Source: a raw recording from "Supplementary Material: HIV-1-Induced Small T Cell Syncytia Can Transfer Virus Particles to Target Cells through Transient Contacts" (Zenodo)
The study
The authors film HIV-1-infected human T cells, with one or several nuclei, in lymph nodes of humanized mice and in 3D gels, to study their shape, movement and dealings with other cells.

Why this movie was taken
It is one of several 3D-culture recordings of infected cells among uninfected ones. Human CEM-SS T cells were infected with VSV-G-pseudotyped NL4-3 Gag-iGFP (only part of the culture is infected; this tagged virus is not fully replicative), embedded in Matrigel the next day and imaged live from about 24 h later at 37 °C, widefield, 40x. The field holds an infected cell the authors identify as a syncytium, plus uninfected cells. Left, green: Gag-iGFP, marking infected cytoplasm and virus particles and excluded from nuclei (maximum projection, gamma 0.7, brightest parts saturate). Right, grey: brightfield of the same field, all cells (minimum projection). Seven planes 2 µm apart are projected, so depth is lost, and out-of-focus light blurs the green. 242 frames, 5 min apart, 0 to 20 h 05 min; about 0.26 µm per pixel. No stimulus is recorded. Pauses and insets were removed; grey rectangles hide the clock and scale bar; labels filled in on five frames may leave smudges.

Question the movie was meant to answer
How does an infected syncytium behave in a 3D gel over many hours, and what, if anything, happens between it and nearby uninfected cells?

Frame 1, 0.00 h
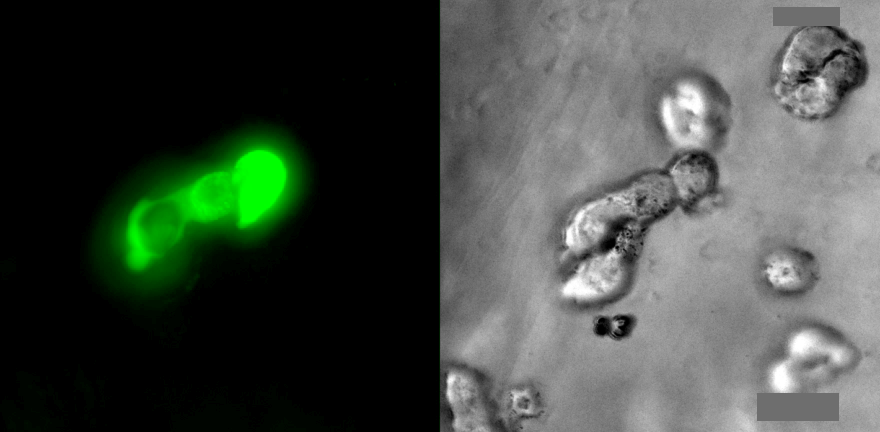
HIV-1-infected CEM-SS T cells sit here among uninfected ones in a 3D gel. VSV-G carried the virus in, but the cells now make NL4-3's own proteins. Gag assembles under the plasma membrane into budding particles, while Env reaches the surface and can bind CD4 and CXCR4 on a neighbour. In other work, such contacts usually become virological synapses that pass virus while the cells stay separate, partly because Gag restrains Env's fusion activity. When that restraint fails, the membranes merge and nuclei share one cytoplasm, forming a syncytium. The movie asks whether such a cell stays intact and motile, and whether it transfers virus to, fuses with or kills its neighbours.

At the start, infection is well advanced: Gag-iGFP fills a lobed body roughly 50 µm long, far longer than a single rounded T cell. One end lobe has a large Gag-poor centre, probably a nucleus, and the granular middle lobe has a fainter one. The opposite lobe is so Gag-rich that it saturates, hiding any nucleus. This sharp difference suggests it may be a separate infected cell, or a compartment that mixes poorly with the rest. Gag-negative cells press along the dimmer end and lie beside the bright lobe, so potential targets are already close, but one frame cannot show fusion or transfer.

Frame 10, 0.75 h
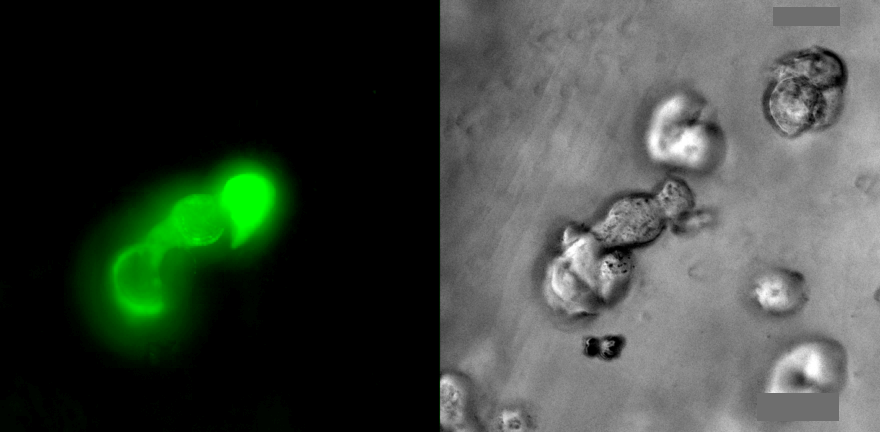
The infected body stays intact and behaves like a polarised cell, remodelling mainly at its dimmer end. Once the drift shared by the whole field is discounted, the Gag-saturated lobe and middle lobe barely move, while the dim lobe shifts and bends by roughly 8 µm, mostly in the last 15 min or so. Its Gag-poor centre narrows, rounds up and finally opens into a crescent, probably a nucleus being squeezed and turned as cortical actomyosin pushes this end forward. The middle lobe now shows a clear round, probably nuclear, centre, with Gag puncta over it that are likely assembly sites, and a broad Gag-filled neck joins it to the dim lobe, supporting shared cytoplasm. The saturated lobe keeps its sharp border, so its continuity remains unproven.

The adjacent uninfected cell changes from elongated to rounder and ends up in the bend. A faint Gag-positive arc appears briefly along it, perhaps a membrane extension, but Gag does not fill that cell, so there is contact without visible fusion.

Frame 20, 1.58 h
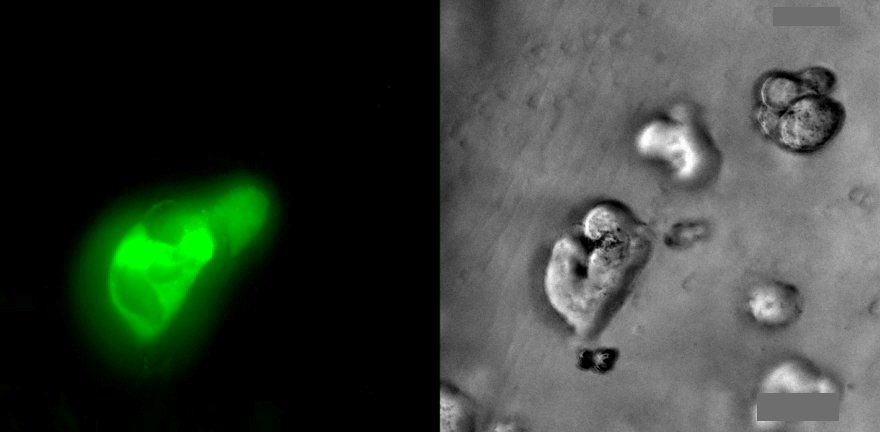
The infected body now contracts, pulling its Gag-rich end forward into the rest and becoming compact. From about 0.9 to 1.4 h the saturated material narrows and slides roughly 15 µm relative to the gel, while the small trailing lobe in brightfield shortens and disappears. This fits actomyosin-driven retraction of a uropod-like rear, where Gag is known to concentrate in polarised T cells (PMC2965768). A dimmer Gag-positive object stays behind, probably another cell or remnant out of focus, so the earlier bright lobe combined moving and stationary parts.

In the last 10 min the moving part joins a broad Gag-filled body with a large oval, probably nuclear, void and a smaller one that may be a second nucleus. This favours continuous cytoplasm, though coming into focus may explain some of the sudden brightness.

The uninfected neighbour climbs out of the bend and wraps along the middle lobe from about 0.8 h. It stays dark in Gag, while bright Gag puncta line the middle lobe's edge facing it, as a virological synapse would. By 1.58 h the middle lobe has sunk into the compact body and the neighbour sits on it as a round, Gag-poor dome with a thin, punctate rim. That rim may be surface-bound Gag or the infected membrane pressed against it; the cell remains separate and unfilled, so this is intimate contact, not yet fusion.

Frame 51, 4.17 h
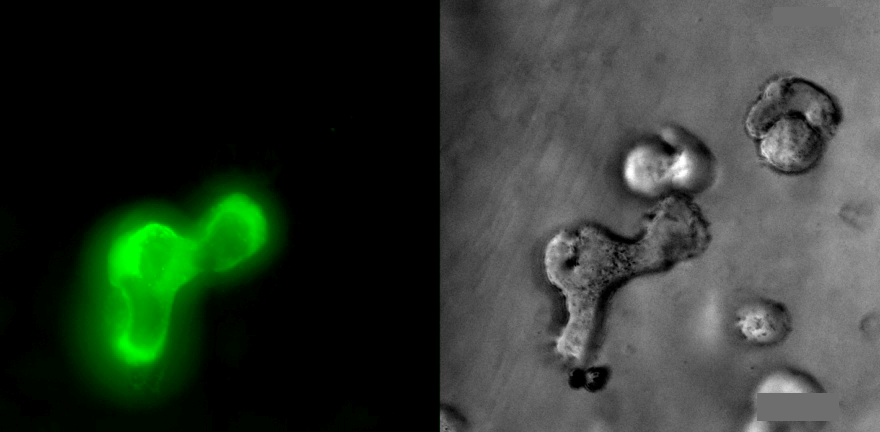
The infected body probably fuses with the uninfected cell pressed against it. Until 1.92 h that cell remains a distinct round cell with its own outline, a Gag-poor interior and Gag puncta on its rim. Between 1.92 and 2.08 h its Gag signal rises from about half to nearly nine-tenths of the neighbouring cytoplasm, the bright seam beside it disappears, and one granular, punctate lobe replaces two cells. No separate uninfected cell re-emerges there. This fits Env opening a pore that let Gag-filled cytoplasm flow in; without a membrane marker, the infected body sliding over the cell cannot be excluded.

The body then unfolds and holds its place, stretching rather than migrating. It reaches back over the dim remnant at 1.92 h, hiding or reabsorbing it. By about 2.8 h it spans roughly 50 µm, with broad necks linking three lobes that each come to show a Gag-poor centre. These are probably at least three nuclei in one cytoplasm, one perhaps from the new partner, though tightly attached infected cells could look similar.

Gag collects as caps at the outer ends of both terminal lobes, perhaps because nuclei displace cytoplasm there or because uropod-like ends pull against each other. By 4.17 h one end lobe has narrowed and its void is drawn out toward the neck, as expected of a deformable nucleus under cortical squeezing. The uninfected cell touching the opposite end stays Gag-negative, without visible fusion or killing.

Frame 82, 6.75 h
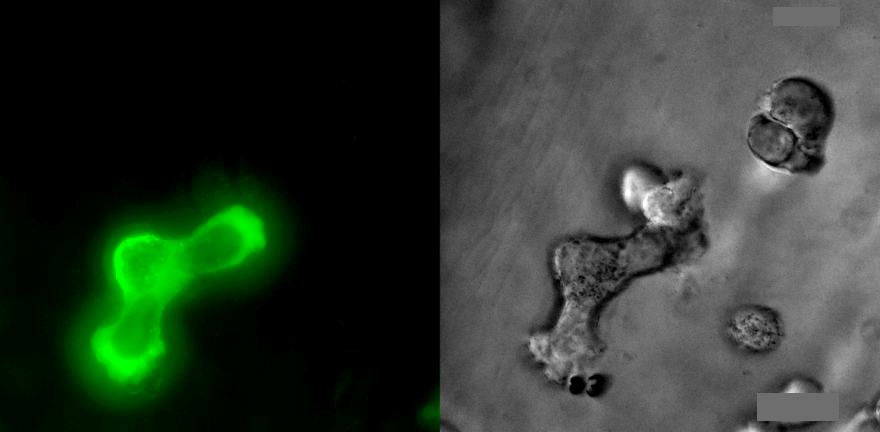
The infected body stays anchored as a three-lobed chain for over 2.5 h, putting its activity into its ends rather than into travel. Both terminal lobes repeatedly ruffle and push out short, irregular protrusions, with Gag still concentrated at their outer caps. Opposing protrusive ends could cancel each other's pull, though adhesion or confinement by the gel could also hold it. The middle lobe folds into a hook at about 4.6 h and opens out again by 5.0 h, while its neck to one end lobe thins and then widens. The three voids persist and granular cytoplasm runs through the neck to the other end lobe, strengthening the case for one shared cytoplasm.

Uninfected cells press against that end lobe from about 5.0 h, rolling and reshaping but staying attached. The faint haze over them may be scattered light; they do not fill with Gag, so prolonged contact has not produced visible fusion. The more distant uninfected pair also keeps rolling. Another Gag-positive cell, probably infected, enters at the field's edge from about 6.3 h.

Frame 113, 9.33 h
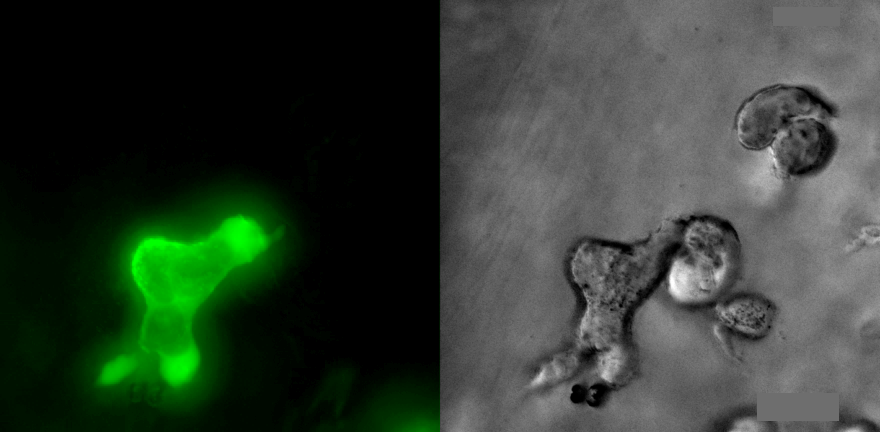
The infected body stays anchored but gathers its nuclei toward the middle, leaving Gag-rich cytoplasm at the tips. Until about 8.0 h it keeps its three lobes. By 8.9 h the void in the end lobe beside the uninfected cells has slid inward and the neck has broadened, so two probable nuclei share one wide, Gag-filled body. Such sliding is hard to explain with merely adherent cells and strengthens the syncytium reading. Actomyosin squeezing or microtubule pulling could drive it.

The opposite end reshapes late: by 9.33 h its cap narrows to one side while a second Gag-rich process appears. Brightfield suggests they connect, but fluorescence dims between them, so a nearly pinched-off fragment or separate infected cell remains possible.

The attached uninfected cells roll around the other tip, where a thin Gag-positive process finally overlaps one of them. A transient bridge to a granular cell around 8.0 h shows no Gag. None of these neighbours fills with Gag, so hours of contact here have not led to visible fusion.

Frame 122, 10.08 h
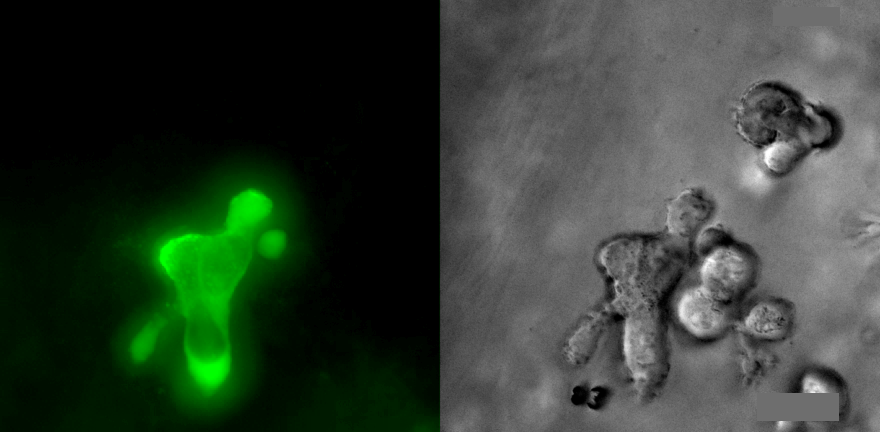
The infected body stays whole as a chain but now appears to shed a small piece of Gag-filled cytoplasm beside its uninfected neighbours. The thin process seen at 9.33 h swells into a bulb by about 9.6 h. The tip it hangs from then swings away from those cells and extends as a blunt finger. By 10.0 h the bulb is a sphere about 7 µm across with no visible link, matching a small dark body against the uninfected cells in brightfield. Opposing pull from retracting tip and adherent neighbours probably thinned its connection, though an undetected tether may remain. The neighbours do not fill with Gag, although a few faint flecks lie over them from about 9.9 h, so this is neither fusion nor demonstrated uptake.

At the opposite end, a nucleus-like void slides outward and draws into a teardrop behind the Gag cap, consistent with squeezing through the neck. The side process thins at its base but keeps a narrow, punctate connection. Two voids in the middle are now divided by a Gag-rich seam, which could be cytoplasm between nuclei or a cell boundary, so shared cytoplasm remains likely rather than proven.

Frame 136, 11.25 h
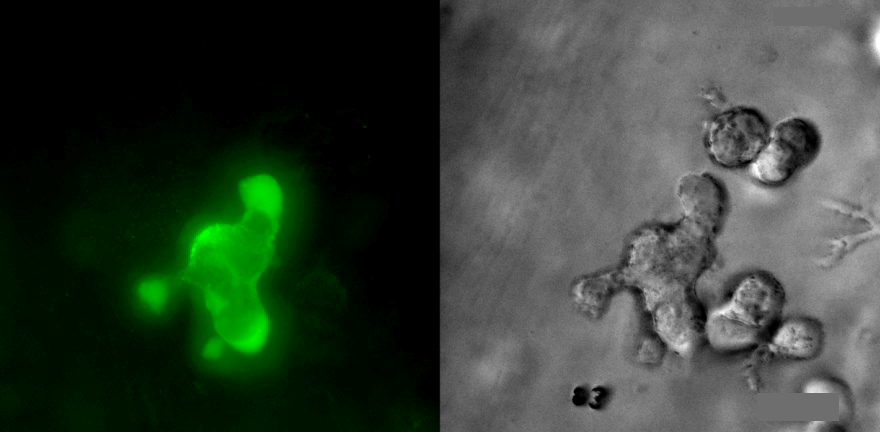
The infected body stays anchored and intact, but competing protrusions remodel its ends. The Gag cap behind the lower teardrop void broadens, splits by 10.67 h into two tips, then one rounds into a bulb while the other extends toward the uninfected cells. By 11.08 h a single cap remains on that side. The first bulb was probably withdrawn, though a smaller, dimmer one at 11.25 h could be the same bulb returning to focus. This fits rival actin-driven fronts, with cortical contraction drawing one back.

Several voids stay packed together behind thin Gag-rich seams, and one now enters the neck of the opposite lobe, probably a nucleus being squeezed through. The side process rounds up but remains joined in brightfield, favouring a tethered extension.

The apparent shed sphere flattens, shrinks and fades until it is no longer distinct. It stayed beside the infected body as the uninfected cells rolled away, so reabsorption, breakdown or defocus seems likelier than uptake. Those neighbours, after hours against the body, now carry faint Gag flecks and streaks that outline part of their surface by 10.9-11.25 h. Bound virus from that contact, or particles released into the gel, are both possible; their cytoplasm does not fill.

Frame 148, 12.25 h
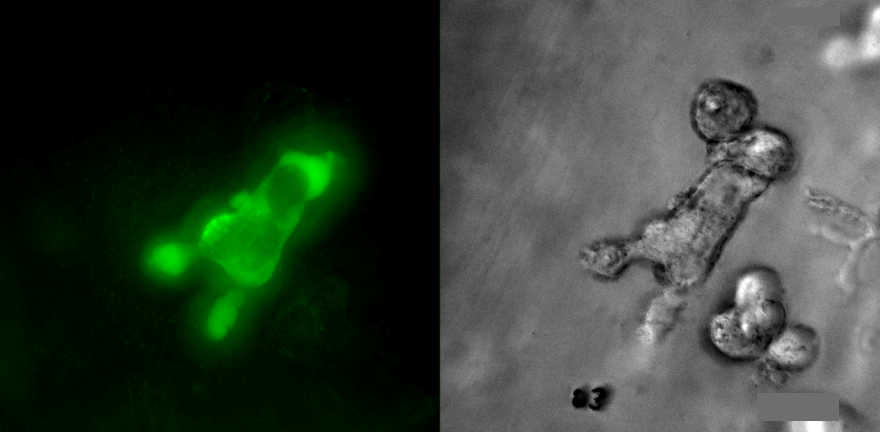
The infected body stops balancing its two ends: it reaches with the upper lobe and withdraws the lower one, each by about 15 µm, while its middle stays put. The void that was entering the neck travels outward to sit just behind the leading Gag cap, and the lower void draws back toward the middle. This fits nuclei being squeezed and pulled through one shared cytoplasm.

Both ends shed surplus Gag-filled cytoplasm into bulbs. The upper cap splits by 11.58 h, and its losing half drifts back and sinks almost completely into the body by 12.25 h. The retracting lower end leaves two bulbs; one shrinks away, while the other becomes a trailing process still joined in brightfield. Bulbs that look detached can thus stay tethered, which favours reabsorption of the earlier sphere.

The uninfected pair touches the advancing tip at about 11.4 h, separates, then stays in contact from 11.92 h. The Gag cap spreads along that contact with a small spike, perhaps an early synapse. At 12.17-12.25 h, 15-20 min after contact resumes, the first faint Gag flecks outline the pair's rounder cell, which had shown no clear puncta before. This probably begins virus transfer from the infected body, either directly or through the partner at the tip. Neither cell fills with Gag. The lower uninfected group is left behind carrying its own faint outline.

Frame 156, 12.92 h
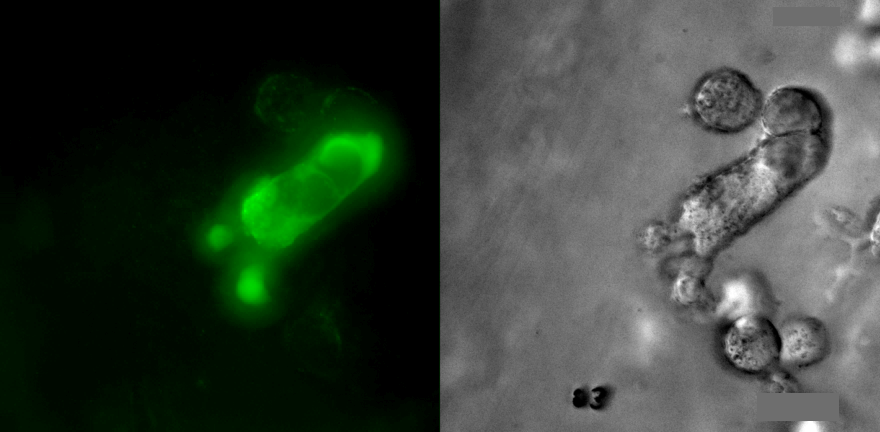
The infected body has stopped anchoring itself and now travels: both front and rear advance steadily by about 12 µm in 40 min, so it keeps its length while the whole body moves. The voids line up in a tube behind the Gag cap, with bright Gag puncta over the rear, as in a polarised T cell with a uropod-like back. The leading void pushes into the cap, leaving Gag around it, probably as contraction drives a nucleus forward. The two trailing bulbs are dragged along, and the side one shrinks, supporting tethers and reabsorption. Sharp seams between voids still leave cell boundaries possible.

The pair becomes visibly loaded with Gag particles, probably virus passed on during this contact. By 12.5 h puncta ring the whole rounder cell, and from about 12.6 h they also mark the cell at the tip, which squeezes past it and rounds up against the front without filling or dying. Surface puncta in unfilled cytoplasm fit transferred or bound virus, not fusion. Binding of free particles is an alternative, since faint specks have become commoner in the gel around the body. A granular cell not pressed against the body still shows no puncta at 12.4 h, while the lower group that had been in contact does, which favours contact. Productive infection is not shown.

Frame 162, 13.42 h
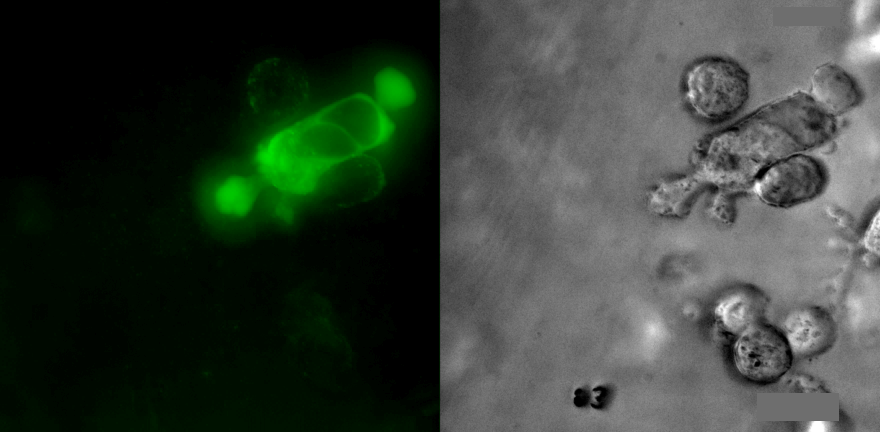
The infected body's rear catches up faster than its front advances, so the polarised cell shortens and packs its two main voids, probably nuclei, against the leading edge. The rear moves about 15 µm while the main cap gains only about 5 µm, as rear contraction would produce. The front extends a blunt process by 13.17 h and withdraws it by 13.25 h, then a Gag-filled bulb appears and enlarges while the cap behind it thins. Cytoplasm is probably being driven through a narrow link into a bleb-like protrusion. At the rear, one bulb shrinks as the side bulb swells, reversing its earlier shrinkage; both remain joined in brightfield, so these are exchanging reservoirs rather than shed fragments.

The uninfected cell at the tip slides round to the flank, mostly from 13.17 to 13.33 h, and presses there intact. Faint puncta ring it and its former partner in their new positions, favouring cell-borne Gag, perhaps bound virus. Neither fills with Gag. The thin seam between voids persists, leaving a cell boundary possible.

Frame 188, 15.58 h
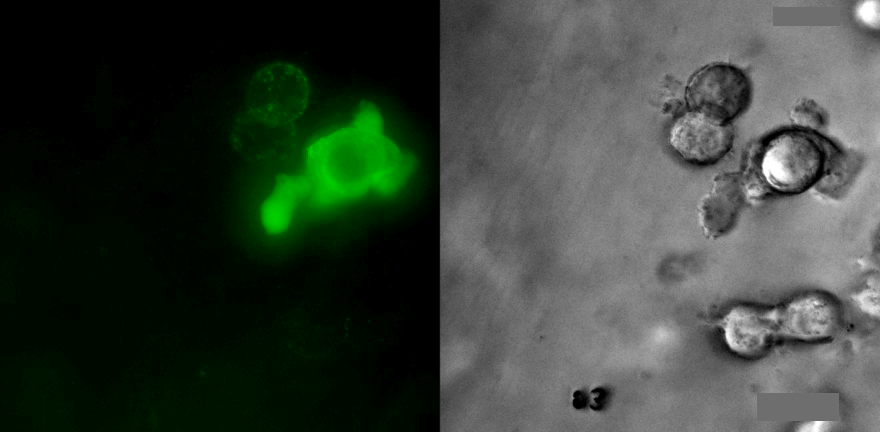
The infected body stops travelling as an elongated tube and contracts into a rounded core, while narrow Gag-filled processes persist at both ends. The two main voids sit end to end at 13.75 h, swing side by side by 14.17 h, and appear as one by 14.83 h. The core is now refractile in brightfield, so cortical contraction has probably stacked the nuclei in depth; the projection cannot show that they, or two cells, merged. The front bulb shrinks and another process forms beside it, while the rear process alternately thins and swells, ending broadly connected. This strengthens the picture of exchangeable cytoplasm.

The flank neighbour probably crosses over or under the body at about 14.17 h, which could explain part of the seam seen then. It seems to rejoin its partner by 14.50 h, and two intact cells sit clear of the core by 14.83 h. Both keep faint surface puncta away from the body, favouring carried Gag, perhaps bound virus, over glare. Neither fills with Gag: long contact has ended without visible fusion or killing.

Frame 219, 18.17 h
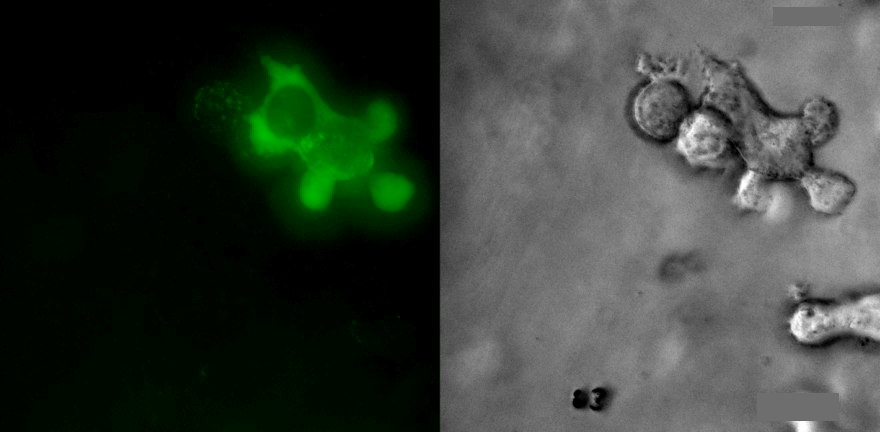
The infected body re-spreads from its rounded core into a four-armed cell, reaching several ways without travelling far. It opens from 16.42 h, and by 16.83 h at least three Gag-poor voids have reappeared, supporting nuclei stacked in depth rather than merged. Gag-filled bulbs tip the arms by 17.33 h, as though contraction drives cytoplasm outward through several protrusions. One void stretches into the arm nearest the uninfected pair by 17.75 h and rounds up there, probably a nucleus entering that arm. Puncta on the middle fit assembly sites. A thin seam between voids recurs, so a cell boundary remains possible.

Contact resumes, so its earlier ending was only temporary. An arm overlaps the nearer uninfected cell by 16.83 h, and at 18.17 h a bright Gag patch covers part of it. This is probably a process wrapping over or under the cell; local transfer or early fusion is possible, but its cytoplasm has not filled evenly. Its partner keeps faint puncta and an intact, round outline.

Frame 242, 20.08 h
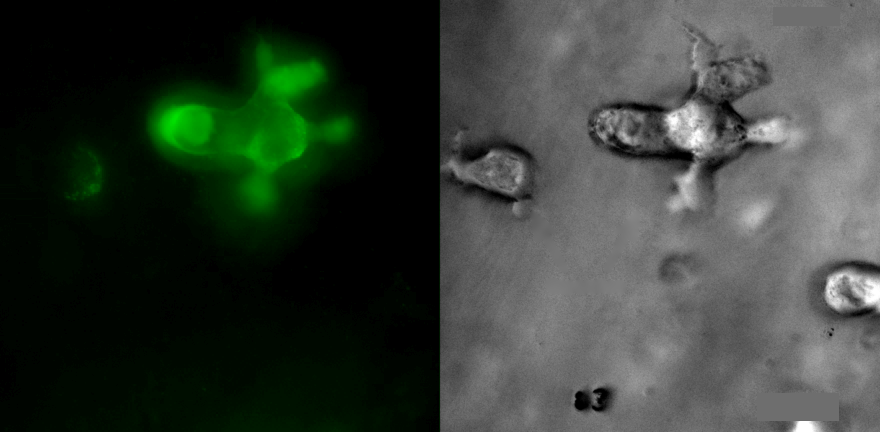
The infected body ends the movie by repolarising: one lobe advances roughly 25 µm as a broad tube while most rival arms weaken. One arm disappears by 19.17 h and two others thin by 20.08 h, although the opposite upper arm enlarges and splits, so competition continues. At the leading tip, a round area pushes into the Gag cap, probably a nucleus driven forward by rear contraction. Puncta persist over the middle, and so does the thin seam, leaving shared cytoplasm likely but unproven.

The bright patch at 18.17 h was probably an overlapping arm tip, not transfer or fusion: it separates from the neighbour by 18.50 h and becomes this leading cap. That refractile neighbour stays over or under the body to the last frame, its edge less distinct from about 19.8 h, so its fate, including late fusion, cannot be judged. The leading tip touches its partner again between about 19.2 and 19.7 h. The partner then crawls clear, intact and about 30 µm away from its 19.42 h position, with puncta gathered at its rear. This is best read as virus-like Gag bound or taken up, then swept back, without cytoplasmic filling or visible death.

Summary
HIV-1-infected T cells make Gag, which assembles at the membrane, and Env, which can bind or fuse neighbours. Here a Gag-filled body with several probable nuclei survives all 20 h by repeatedly remodelling, probably through cortical actomyosin and competing protrusions. It contracts at about 0.9–1.6 h and probably fuses with the uninfected cell pressed against it at about 2.0 h: that cell's Gag-poor interior fills and the boundary vanishes. By 2.8 h it is a three-lobed chain that stays anchored until about 11 h. Its nucleus-like voids slide between lobes (8.9–11.25 h), and Gag-rich tips form bulbs that mostly stay tethered. From about 11.4 h one end extends as the other retracts. The whole body then travels (12.25–12.92 h), shortens as its rear catches up (13.42 h), rounds up (14.8–15.6 h), re-spreads into arms (16.4–18.2 h) and finally advances one broad lobe (20.08 h). Later neighbours touch it, roll along it and mostly leave. Faint Gag flecks mark the long-attached group from about 10–11 h. Clear puncta ring the uninfected pair from 12.2–12.6 h, soon after contact resumes at 11.92 h. None of these cells visibly fills with Gag.

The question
The movie answers largely. It shows that the infected body is long-lived, highly deformable and intermittently motile, alternating anchorage (2.8–11 h), travel (12.25–13.42 h), rounding and branching. Contact with uninfected cells seems to have two outcomes. One early neighbour is probably absorbed by fusion (about 2.0 h). The later pair gains surface Gag within 15–35 min of renewed contact, keeps its puncta when clear of the body, and survives without visible fusion through most of the movie, which makes virus transfer through contact the best reading. Particles caught from the gel remain an alternative, and productive infection is not shown. One neighbour still overlaps the body at the end, so late fusion there cannot be excluded. In other work most HIV-1 synapses likewise end in separation (PMC6950393). Sliding voids (8.9–12.25 h) support a syncytium, but without a nuclear or membrane marker its shared cytoplasm remains likely rather than proven.

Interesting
1. Puncta gather at the rear of the departing neighbour (20.08 h). It may sweep captured particles into a uropod and carry them to other cells. I am fairly confident that the puncta belong to this cell and came from contact with this body, less so that they are infectious virus. Confocal tracking with a distinct target-cell label, protease stripping and CD4 or Env blockade would separate bound, internalised and newly made Gag.

2. Tip bulbs swell, shrink and look detached in fluorescence while brightfield shows links (11.25–13.42 h). They may be cytoplasmic reservoirs that relieve pressure when cortical contraction outpaces retraction. Tethering is fairly sure, the mechanism is not. Photobleaching a bulb, with a membrane marker and myosin II inhibition, would test exchange and cause.

3. One seam vanishes as the early neighbour fills with Gag (about 2.0 h), yet a thin Gag-rich seam later recurs between voids (clear at 13.42 h). The first fits fusion; the second could be cytoplasm squeezed between nuclei or an unfused boundary. I am moderately confident of the fusion and cannot decide the later seam. Nuclear and membrane labels, a target-cell dye and an Env-deleted or fusion-inhibitor control would decide both.

